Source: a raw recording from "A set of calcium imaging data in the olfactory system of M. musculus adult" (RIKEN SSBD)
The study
In vivo two-photon GCaMP imaging of the adult mouse olfactory system (sensory neuron cell bodies, their axon terminals in glomeruli, and mitral/tufted cells), comparing activity during nasal airflow and during odors at several dilutions.

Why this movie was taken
It is one recording of many, not chosen for what it shows, and may be uneventful. Olfactory bulb of a living, tracheotomized mouse; GCaMP3 in mitral/tufted cells (dendrites in glomeruli, inferred). Odor: butyric acid 1:100 (inferred from the label), lasting 12 s; onset about 55 s is inferred from other sampled trials, not recorded. Artificial sniffing, one cycle per 0.6 s (inferred). Both panels show the same 505 x 24 µm strip. Top: fluorescence (gray). Bottom: dF/F against the 48-53 s mean; black no change, red +30%, yellow +80%, white +150% or more, blue -25%, cyan -50%. 253 frames, 0.111 s apart, each averaging 3 scans, from 48.0 to 75.9 s of 81 s. Blurred; no motion or bleaching correction.

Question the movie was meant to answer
Does mitral/tufted cell fluorescence change around the odor period or with the sniff cycle, and if so where, when and in which direction?

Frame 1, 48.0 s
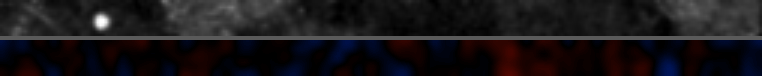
Mitral and tufted cells, the output neurons of the olfactory bulb, are at rest here or following the artificial airflow, before the presumed odor. Each typically sends one apical dendrite into a single glomerulus, where axons of sensory neurons sharing one odorant receptor release glutamate onto it. Calcium entering the excited dendrite brightens GCaMP3, while periglomerular and granule cell inhibition can restrain firing. Because mitral and tufted cells often fire spontaneously, inhibition can also lower resting calcium, so odor may move the signal either way.

Two brighter, fine-textured patches, one about 80 µm wide and the other cut off by the strip's end, are probably glomerular dendritic tufts, separated by dimmer neuropil. The compact, very bright body, about 10 µm across, is probably a labelled soma, perhaps an external tufted cell. Its brightness may reflect high expression or calcium load rather than current firing.

Relative to the 48-53 s mean, small rises and falls are scattered across the strip, with a weak rise in the dim neuropil between the two patches. Neither patch is uniformly active, so this looks like baseline fluctuation plus noise. One frame cannot show sniff locking; the experiment asks whether airflow and then butyric acid recruit or suppress particular glomeruli.

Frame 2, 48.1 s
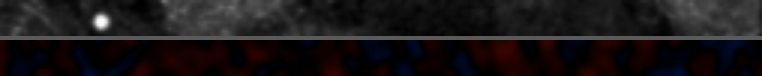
The mitral and tufted cells remain at baseline, with no glomerulus clearly recruited or suppressed over this tenth of a second, roughly a fifth of one artificial sniff. The small rises and falls have mostly rearranged rather than grown. The wide dendritic patch now leans faintly positive, while the cut-off patch stays mixed around zero and the bright presumed soma holds steady.

GCaMP3 signals in neurons generally take a few hundred milliseconds to decay, so a real calcium rise should outlast one frame. Spots that vanish or change sign this quickly are therefore probably photon noise or slight tissue movement. The weak rise in the dim neuropil between the patches partly persists but has faded, so it could be a small decaying calcium signal, though it is too close to the flicker to tell. Sniff-locked activity would have to recur in the same place about every 0.6 s.

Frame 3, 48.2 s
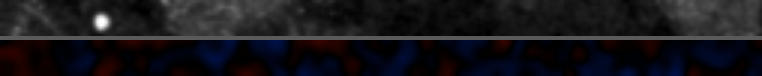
The mitral and tufted cells stay close to baseline, but two separate regions tip downward together. The wide dendritic patch goes from about 2% above its mean to 1% below and now holds several weakly negative spots, and the dim neuropil nearer the cut-off patch falls by about the same amount. The neuropil midway between the patches, the cut-off patch and the presumed soma barely change.

A dip shared by regions some 150 µm apart is unlikely to be one glomerulus being inhibited, since that should stay within its own tuft. A common sniff-phase swing in calcium is plausible: a few percent in a tenth of a second is not too fast for GCaMP3, whose decay constant is reported near 150 ms from high calcium (PMC4429559). A slight focus shift from pulse or airflow should also touch the tissue in between, so it fits less well, but changes this small could still be noise.

The earlier weak rise in the neuropil has shrunk to a small remnant surrounded by slightly negative signal, so whatever raised it lasted no more than two or three tenths of a second.

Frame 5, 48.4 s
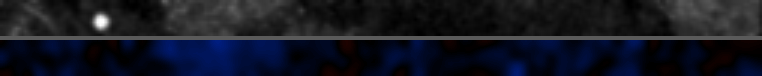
The dendritic tuft in the wide, presumed glomerulus now falls below its baseline mean as a unit, the first change here that respects a glomerular outline. The drop builds over two successive frames, first patchily and then across nearly the whole patch, reaching 8-9%. The dim neuropil nearer the cut-off patch falls alongside it, to about 4% below its mean, while the neuropil midway falls only about 2%, the cut-off patch stays near zero and the presumed soma shows no change.

The dip is therefore deepest in one glomerulus but shared with a second, separate region, which points to a common input rather than to inhibition confined to one tuft. Mitral and tufted dendrites in one glomerulus are coupled and driven together, so their calcium could sink as a group between bursts or sniffs, and about 0.2 s is plausible for GCaMP3 decay. Active inhibition is possible but not needed. A focus shift is less likely, since the texture holds its place and the tissue between is less affected, but not excluded. Because the mean includes later frames, the tuft is probably more active at other times in this pre-odor window. Recovery and recurrence near 0.6 s would support sniff locking.

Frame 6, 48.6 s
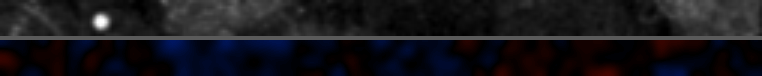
The dendritic tuft in the wide presumed glomerulus is recovering from its dip: its mean signal climbs from about 8% to 4% below baseline, with much of the interior close to baseline and weaker negative signal left at one edge and along the upper part. Fine texture within the tuft stays in place while brightening slightly, which argues against sideways movement, though not against a small change in depth.

The dim neuropil nearer the cut-off patch recovers sooner, from about 4% below to 2% above its mean in the same tenth of a second. Both regions turn upward together, as expected if calcium re-enters their dendrites with the next airflow-driven input, and the quicker rise in the neuropil suggests its input arrives slightly earlier or is stronger at first. Release from brief inhibition could produce the same return. The rise is several times the frame-to-frame scatter of quieter parts of the strip, so noise alone is unlikely.

The cut-off patch remains near zero and the presumed soma is steady, so the change stays selective. The fall and partial recovery span less than one sniff, so sniff locking remains untested until they repeat.

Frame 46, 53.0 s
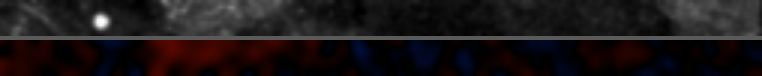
The dendritic tuft of the wide presumed glomerulus rises and falls once per artificial sniff, on cycle after cycle of this pre-odor period. Its calcium swings between roughly 5-7% below and 3-9% above its mean with a fitted period of 0.60 s. In the last full cycle it climbs from 6-8% below baseline at 52.6 s to 9-10% above at 52.9 s and is still raised at 53.0 s. The rise fills the tuft and stops near its border, while its fine texture brightens in place.

A shared calcium influx into coupled mitral/tufted dendrites is the likeliest cause, probably driven by airflow-activated sensory axons. Sensory neurons are known to respond to air pressure (PMC8007577), and some superficial tufted cells follow inhalations of clean air (PMC6597857).

The dim neuropil nearer the cut-off patch carries the same rhythm at about 3-4% either side of its mean, peaking roughly 0.05 s earlier, so it is probably a second, faintly labelled airflow-responsive region, perhaps another glomerulus. The neuropil midway between the patches hardly follows the sniff, under 1%, and the presumed soma does not clearly follow it, which makes tissue movement an unlikely source. The cut-off glomerulus follows only faintly, about 1%. With odor onset presumed near 55 s, this is pre-odor activity around an unchanged baseline.

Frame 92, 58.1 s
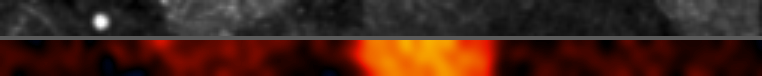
Butyric acid has probably arrived and recruited a glomerulus that was nearly silent at rest. At 55.6-55.7 s a sharply bounded tuft about 90 µm wide rises out of the dim neuropil between the two patches. Its first rise reaches about 33% at 55.9 s and sags to about 20%, and the next sniff carries it to about 63% at 56.4 s. Its low resting brightness fits low resting calcium, though sparse labelling could contribute. Sensory axons carrying a butyric-acid-sensitive receptor presumably now excite its mitral/tufted dendrites.

The tuft then rides up and down once per sniff, in its middle from about 77% above baseline at 57.6 s to 43% at 58.0 s and up again at 58.1 s, as expected if each sniff renews the excitation. The wide glomerulus responds on the same first sniff, rising a frame later to about 35% at 56.0 s. It keeps peaking at 30-35%, each time 0.1-0.2 s after its neighbour, then falls to about 12% by 58.1 s. That lag suggests different input timing or inhibition, and argues against shared tissue movement.

The neuropil nearer the cut-off patch lifts by about 6% while keeping its rhythm. The cut-off glomerulus peaks at about 8% around 56.4 s and then settles lower. Fine processes beyond the presumed soma brighten by 5-10%, starting nearly a second after the others. The soma itself changes by no more than about 6%.

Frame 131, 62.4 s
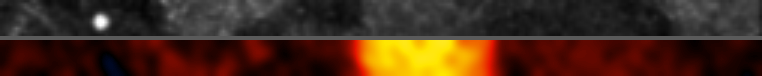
The butyric-acid-recruited glomerulus responds on every sniff of this interval with little sign of fading. In its middle, mitral/tufted calcium falls from about 80% above baseline at 61.8 s to 40% at 62.2 s, then returns to nearly 80% by 62.4 s, about the same range as around 58 s. The cycles repeat at 0.60 s without a break, so the locking to the artificial sniff is clear. Each sniff probably renews sensory axon input, while ongoing firing and GCaMP3's decay, with a reported time constant of about 150 ms (PMC4429559), keep the signal from returning to rest between sniffs.

The wide glomerulus again peaks just over a tenth of a second later, at about 25% at 62.0-62.1 s as its neighbour falls, and then sinks below 10%. This repeated lag favours a stable difference in input timing or local inhibition over a chance fluctuation. Unlike its neighbour it is weakening: its peaks have slipped from 30-35% in the first few sniffs to about 25%, so receptor adaptation or growing inhibition may be acting on this glomerulus. Since it already cycled before the presumed odor, airflow probably drives part of its rhythm. The cut-off glomerulus remains weakly raised, at about 4%, and the presumed soma is nearly steady; the small negative spot at its edge fits a slow sideways tissue shift of about half a micrometre.

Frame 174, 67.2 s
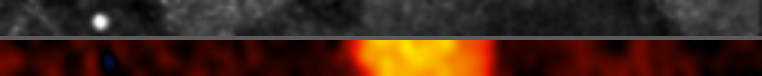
The butyric-acid-recruited glomerulus is still excited at about the presumed odor end (67 s), so its mitral/tufted dendrites have sustained their response for more than 11 s. Its sniff peaks in the middle of the tuft remain near 75% above baseline, against about 80% earlier, and its mean across sniffs has hardly moved. Any receptor adaptation or inhibition acting on this glomerulus is therefore slight.

Within one sniff, this tuft falls from about 75% at 66.6 s to 43% at 66.9 s, then returns to 70% by 67.2 s and may still be rising. The wide glomerulus rises as its neighbour turns down, peaks near 25% at 66.8 s and drops to about 6% by 67.2 s. Its peak trails by about a quarter of a cycle, roughly 0.15 s, sniff after sniff, and it was also the slightly later of the two on the first odor sniff, so a lag is the simplest reading. Its peaks are mostly about 20%, well below the 30-35% of the first sniffs. Two glomeruli sampling the same air thus adapt differently, as glutamate input to mitral/tufted dendrites also does across glomeruli (PMC8059884).

The cut-off glomerulus stays weak. The presumed soma has opposite-signed edges, matching a sideways tissue shift that has now reached about 0.7 µm.

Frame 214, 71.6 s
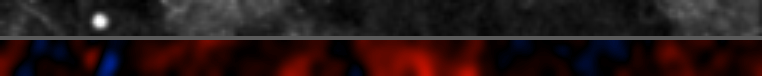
The butyric-acid-recruited glomerulus has shut off: after a last full sniff peak just before 67.3 s, its mitral/tufted calcium falls to about 40% by 67.5 s, fails to rise with the next sniff and settles near 15% by 68.2 s. Sensory axons have probably lost most of their drive as odor cleared, and the tuft's large sniff-locked swings are gone.

The end of the odor also provokes changes elsewhere. Fine processes beyond the presumed soma brighten to about 19% around 68.0 s, well above their level during the odor, and fade by about 70 s. Meanwhile the neuropil nearer the cut-off patch dips to about 6% below baseline and stays mostly negative until nearly 70 s. The first looks like an offset response, perhaps rebound or release from inhibition; the second could be lasting inhibition or loss of airflow drive. Off responses in mouse glomeruli are known (PMC13066794).

The elevation left in the recruited tuft, about 15-20% in its middle by 71.6 s, has outlasted the odor too long for GCaMP3 decay alone. Lingering odor or continued firing could sustain it; the sideways shift seen at the soma is too small to explain it, but a depth change remains possible.

The wide glomerulus cycles through the whole transition, peaking at about 20% at 67.9 s and 15% at 70.9 s, then falling just below baseline at 71.2-71.3 s and partly recovering by 71.6 s, which supports an airflow-driven rhythm that odor had enlarged.

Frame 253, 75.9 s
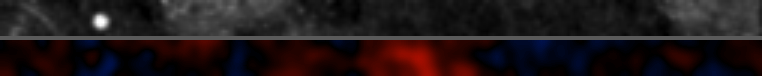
The wide glomerulus still follows the artificial airflow almost 9 s after the presumed odor end, cycle after cycle. Its mitral/tufted calcium sits just below baseline at 75.3-75.5 s, rises to 10-13% at 75.7 s and falls to about 2% by 75.9 s. The swing, about 11% from trough to peak on average, is back to its pre-odor size, compared with about 16% during odor. Odor therefore lifted and modestly enlarged a rhythm that airflow alone sustains, probably through airflow-sensitive sensory axons. The neuropil nearer the cut-off patch has also regained its sniff rhythm and its resting level, so its dip after the odor was transient and bleaching is small.

The butyric-acid-recruited glomerulus stays mostly shut off. The elevation in its middle is slowly fading, to about 14% on average with a brighter streak near 20%, and barely follows the sniff. Continued activity in some dendrites is possible. The presumed soma's opposite-signed edges show that the tissue is still displaced sideways by about 0.7 µm, which is too little to create the streak, but a lasting depth shift is as plausible as firing.

The cut-off glomerulus and nearby neuropil rise weakly together at 75.5-75.7 s, to about 4-6%, then fade. In the cut-off glomerulus this is little more than its faint sniff rhythm, so shared input or out-of-focus signal is likelier than selective recruitment.

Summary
Sensory axons excite mitral/tufted dendrites within each glomerulus, and GCaMP3 reports the resulting calcium. Before the presumed odor, the wide glomerulus swings about ±6% on every 0.6 s artificial sniff, and the dim neuropil nearer the cut-off patch swings ±3-4%, both probably driven by airflow; the dim tuft between them barely follows. At 55.6-55.7 s that tuft is recruited. Its first rise reaches only 33%, but from about 56.4 s it cycles between roughly 35 and 70% (40 and 80% in its middle), renewed by each sniff and hardly fading. The wide glomerulus is lifted on the same first sniff and peaks about 0.15 s after its neighbour, but its peaks decline from 30-35% to about 20%. The recruited tuft makes its last full peak at 67.3 s and collapses by 68.2 s, so the response lasts about 12 s, matching the inferred odor duration. At offset, fine processes beyond the presumed soma brighten to about 19%, and the dim neuropil dips below baseline for about 2 s. Afterwards the wide glomerulus returns to its pre-odor rhythm and a weak, slowly fading elevation stays in the recruited tuft.

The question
Yes for odor: one glomerulus rises by 35-70% from about 55.7 to 67.5 s, the wide one is lifted and then declines, and the cut-off glomerulus rises by only 4-8%. Three further trials of the same field show the same sequence. Yes for the sniff cycle: the wide glomerulus is modulated throughout, before, during and after odor, and its swing grows from about ±6 to ±8-9% early in the odor; the recruited tuft is modulated mainly during odor. I saw no sustained suppression during odor, but the neuropil nearer the cut-off patch falls 3% on average, 6% at most, below its pre-odor mean after offset (about 67.8-69.5 s). A slow sideways drift of about 0.7 µm explains the soma's opposite-signed edges but not these responses. Without odor, airflow or blank-trial records, butyric acid as the cause and the true sniff phase remain inferred.

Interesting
1. Neighbouring glomeruli peak a quarter of a cycle apart, and the wide one's rhythm shifts about 0.1 s later during odor than before it. Receptor kinetics, the balance of airflow and odor drive, or lateral inhibition could cause this. I am confident of the offset, not of its cause. Record airflow, vary the sniff period, and block GABA receptors.

2. The two glomeruli change in opposite ways: the recruited one starts small on the first sniff and then holds steady, while the wide one is strongest on the first sniffs and weakens by about a third or more. Different receptor sensitivity or adaptation is likely, and mixed dynamics across glomeruli are known for glutamate input (PMC8059884); an airflow change at odor onset could also boost the wide one. Measure odor with a photoionization detector, add blank trials, and image sensory terminals.

3. Odor offset has its own response: fine processes brighten, the dim neuropil dips for about 2 s, and the recruited tuft's middle fades only from about 22% to 14% over the last 7 s. Off responses that persist for seconds occur in mouse glomeruli (PMC13066794), but a depth shift could contribute to the lingering streak. Test with a calcium-independent second label, blank trials and longer recordings.

